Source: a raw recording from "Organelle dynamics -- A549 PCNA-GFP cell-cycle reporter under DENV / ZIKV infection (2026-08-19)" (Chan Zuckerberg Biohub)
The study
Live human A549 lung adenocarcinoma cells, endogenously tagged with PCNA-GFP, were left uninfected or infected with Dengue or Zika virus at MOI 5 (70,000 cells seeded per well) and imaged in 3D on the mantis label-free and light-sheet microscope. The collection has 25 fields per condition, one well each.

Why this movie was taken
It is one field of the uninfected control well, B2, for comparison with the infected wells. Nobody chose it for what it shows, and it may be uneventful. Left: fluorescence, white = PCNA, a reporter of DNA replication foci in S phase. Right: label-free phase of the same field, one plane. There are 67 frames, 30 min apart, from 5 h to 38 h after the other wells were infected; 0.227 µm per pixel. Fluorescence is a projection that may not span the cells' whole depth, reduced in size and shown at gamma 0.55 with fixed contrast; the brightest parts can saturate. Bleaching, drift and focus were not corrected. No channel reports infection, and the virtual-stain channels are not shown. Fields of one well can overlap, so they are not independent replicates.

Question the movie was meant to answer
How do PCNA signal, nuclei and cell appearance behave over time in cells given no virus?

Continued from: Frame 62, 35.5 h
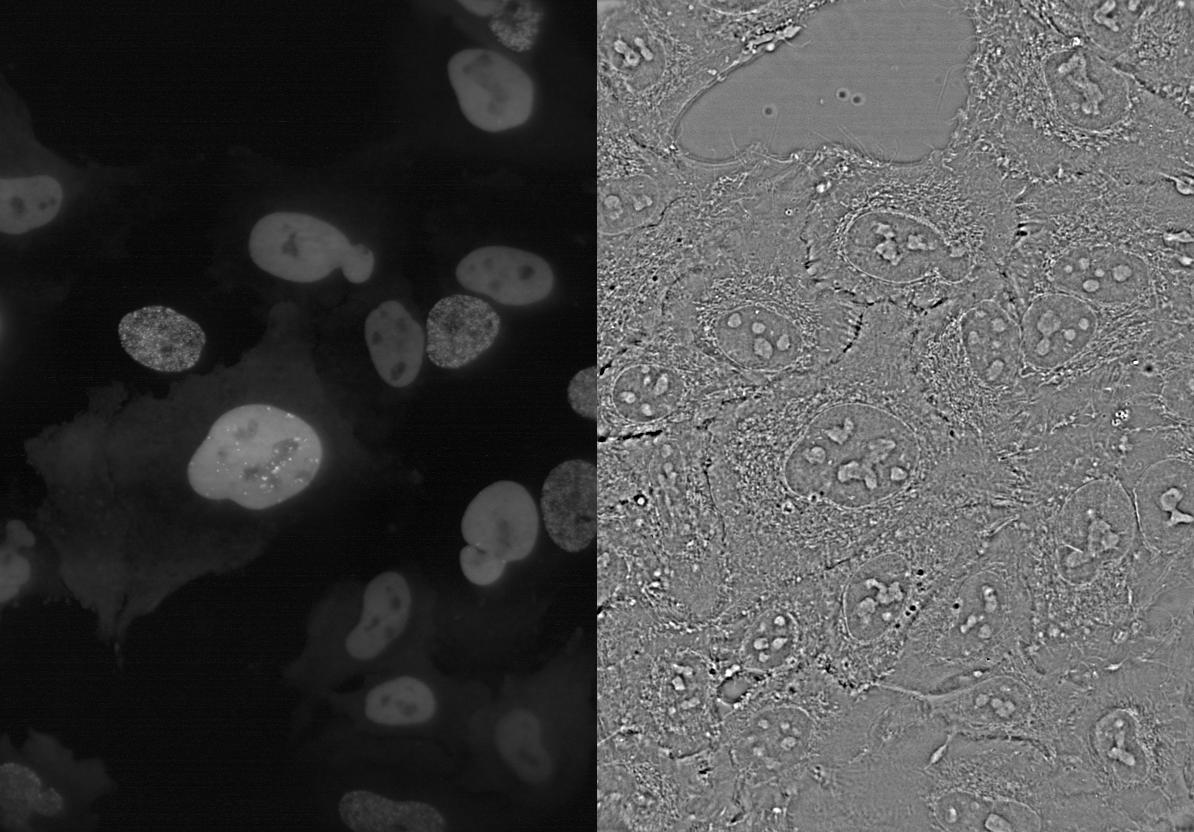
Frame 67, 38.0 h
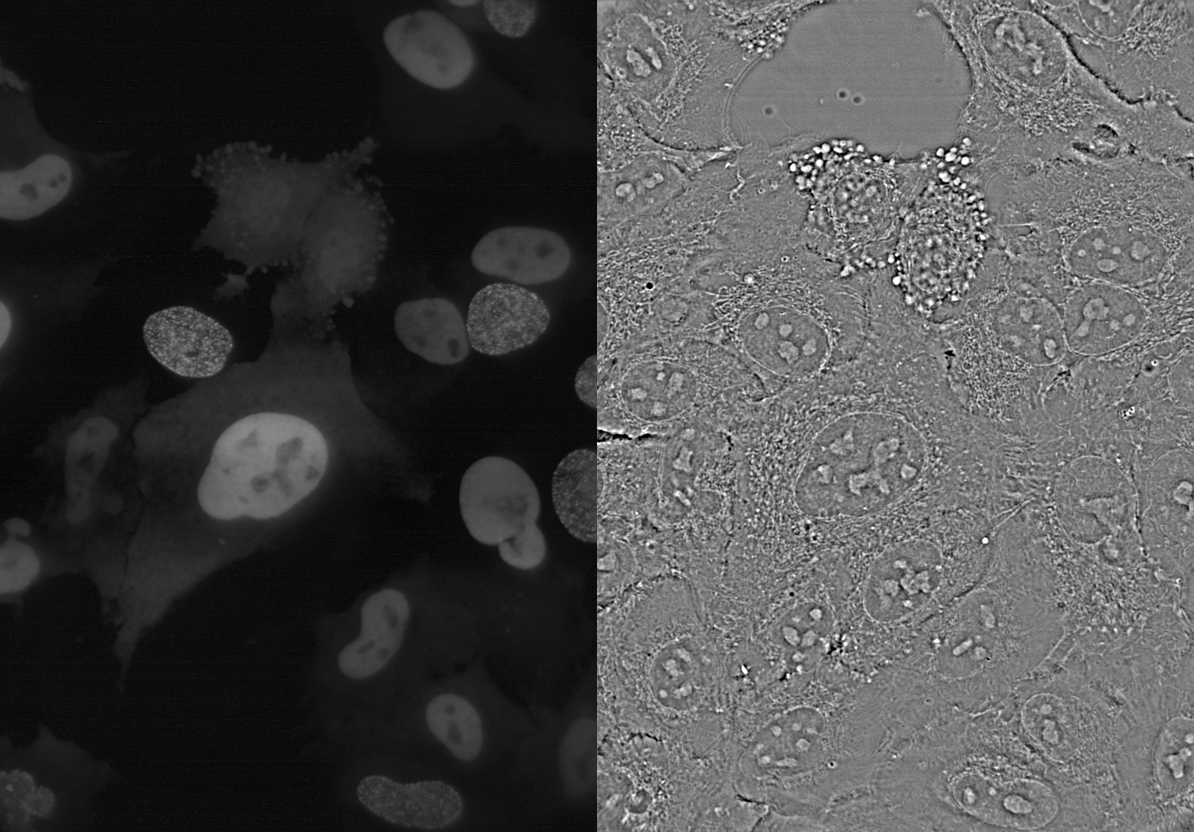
The budded nucleus has divided, confirming that its loss of foci at 31.5 h marked G2. Its PCNA turned mottled and its nucleoli blurred by 36.5 h. At 37.0 h the cell was a sphere with a thin PCNA-poor bar, probably the metaphase plate, and by 37.5 h it had split. Its blebbing daughters are now flattening, with faint central PCNA suggesting that import is resuming. G2 lasted about 5 h. So a cell whose nucleus apparently ruptured at 10.0 h went on to replicate and divide in two; whether the bud's DNA joined the plate is unresolved.

The central nucleus lost its last dots by about 37.0 h and is now even and G2-like, so its S phase took about 16 h.

The far-left nucleus re-emerged faintly from 36.5 h and more clearly by 37.5 h, knobbed as before, without the cell rounding, so its envelope has probably been repaired.

The two upper nuclei that shared one cell body at 5.0 h still show no foci after 33 h of filming. Their nuclear PCNA has stayed roughly steady, so they may be in a very long G1 or arrested.

By the last frame, this uninfected field is still replicating and dividing asynchronously, with no clear cell death in this interval. The upper gap has lost about three quarters of its first-frame area.

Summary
These uninfected A549 cells cycled without synchrony. PCNA, the clamp that holds DNA polymerase on its template, was diffuse in G1 and G2, gathered into foci in S phase and spread through the whole cell once the nuclear envelope broke down at mitosis. After division, nuclei took it up again within about an hour.

The giant cell was in G2 at 5.0 h, broke down its envelope by 6.0 h and made two daughters by 7.0 h. Its central daughter waited about 13.5 h in G1, replicated from 20.5 to about 37.0 h and ended in a G2-like state. Other cells lost their last foci and then divided: at 13.5, 21.0, 23.5, 30.5, 31.5 and 37.5 h, with three more partly hidden by the field edge (about 9.5, 11.0 and 29.0 h). Their apparent G2 lasted 2–5 h. G1 varied most, from about 6.5 to 16.5 h, and two neighbouring nuclei never replicated in 33 h.

Foci usually began clustered, became fine and dense, then coarsened into a few bright sites that mostly vanished within one or two frames. Daughters respread quickly, and the cells narrowed the upper gap by about three quarters without closing it by 38.0 h.

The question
The movie answers this clearly for individual cells, but only partly for the uninfected population. Without virus, PCNA alternated between diffuse pool and foci (5.0, 10.0, 19.0 and 28.5 h), and loss of foci was repeatedly followed by division. Nuclei kept clear nucleoli in interphase, though several were lobed, budded or in separate bodies. Cells stayed spread except around mitosis, when they rounded and blebbed, as the daughters still do at 38.0 h. I saw no clear death; the granular cell at 5.0 h flattened, replicated and survived. Infected-well analysis should therefore not count brief rounding, blebbing, misshapen nuclei or cytoplasmic PCNA alone as virus damage. One field, cells without detectable PCNA and possible drift prevent reliable population rates.

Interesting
1. Several cells showed clustered foci before finer ones in early S, whereas HeLa cells are described as starting with small foci (PMC3447815). Early origins may fire in groups before firing spreads, although damage or focus could contribute. I am moderately confident in the pattern, not the cause. Five-minute imaging with EdU pulses and γH2AX staining would test it.

2. Three cells lost nuclear PCNA to the cytoplasm in interphase and regained it without rounding (from about 10.0, 23.5 and 35.5 h), suggesting envelope rupture and repair. The first grew a bud as it leaked, then replicated and divided at 37.5 h; the second, holding several nuclear bodies, entered S within about two hours; the third had a knobbed nucleus. Rupture may be survivable and favoured by sharp curvature, as lamin work in A549 and other cells suggests (PMC8928808). I am fairly confident about the leaks, less about their cause. An NLS reporter with cGAS or BAF would test it.

3. S phase took about 13.5–18.5 h, against mean values of 7.6–10.1 h in three other human lines (PMC6423720), and was not longest in the giant daughter. Extra genome copies may replicate in parallel, while light stress or tagging may slow all cells. G1 differed even between sisters: one pair began S 3.5 h apart, another 1 h apart. Sister differences in G1 length are known elsewhere (PMC5464964). The durations are fairly secure; ploidy is a guess. DNA-content measurement and lower-light or untagged controls would separate these.

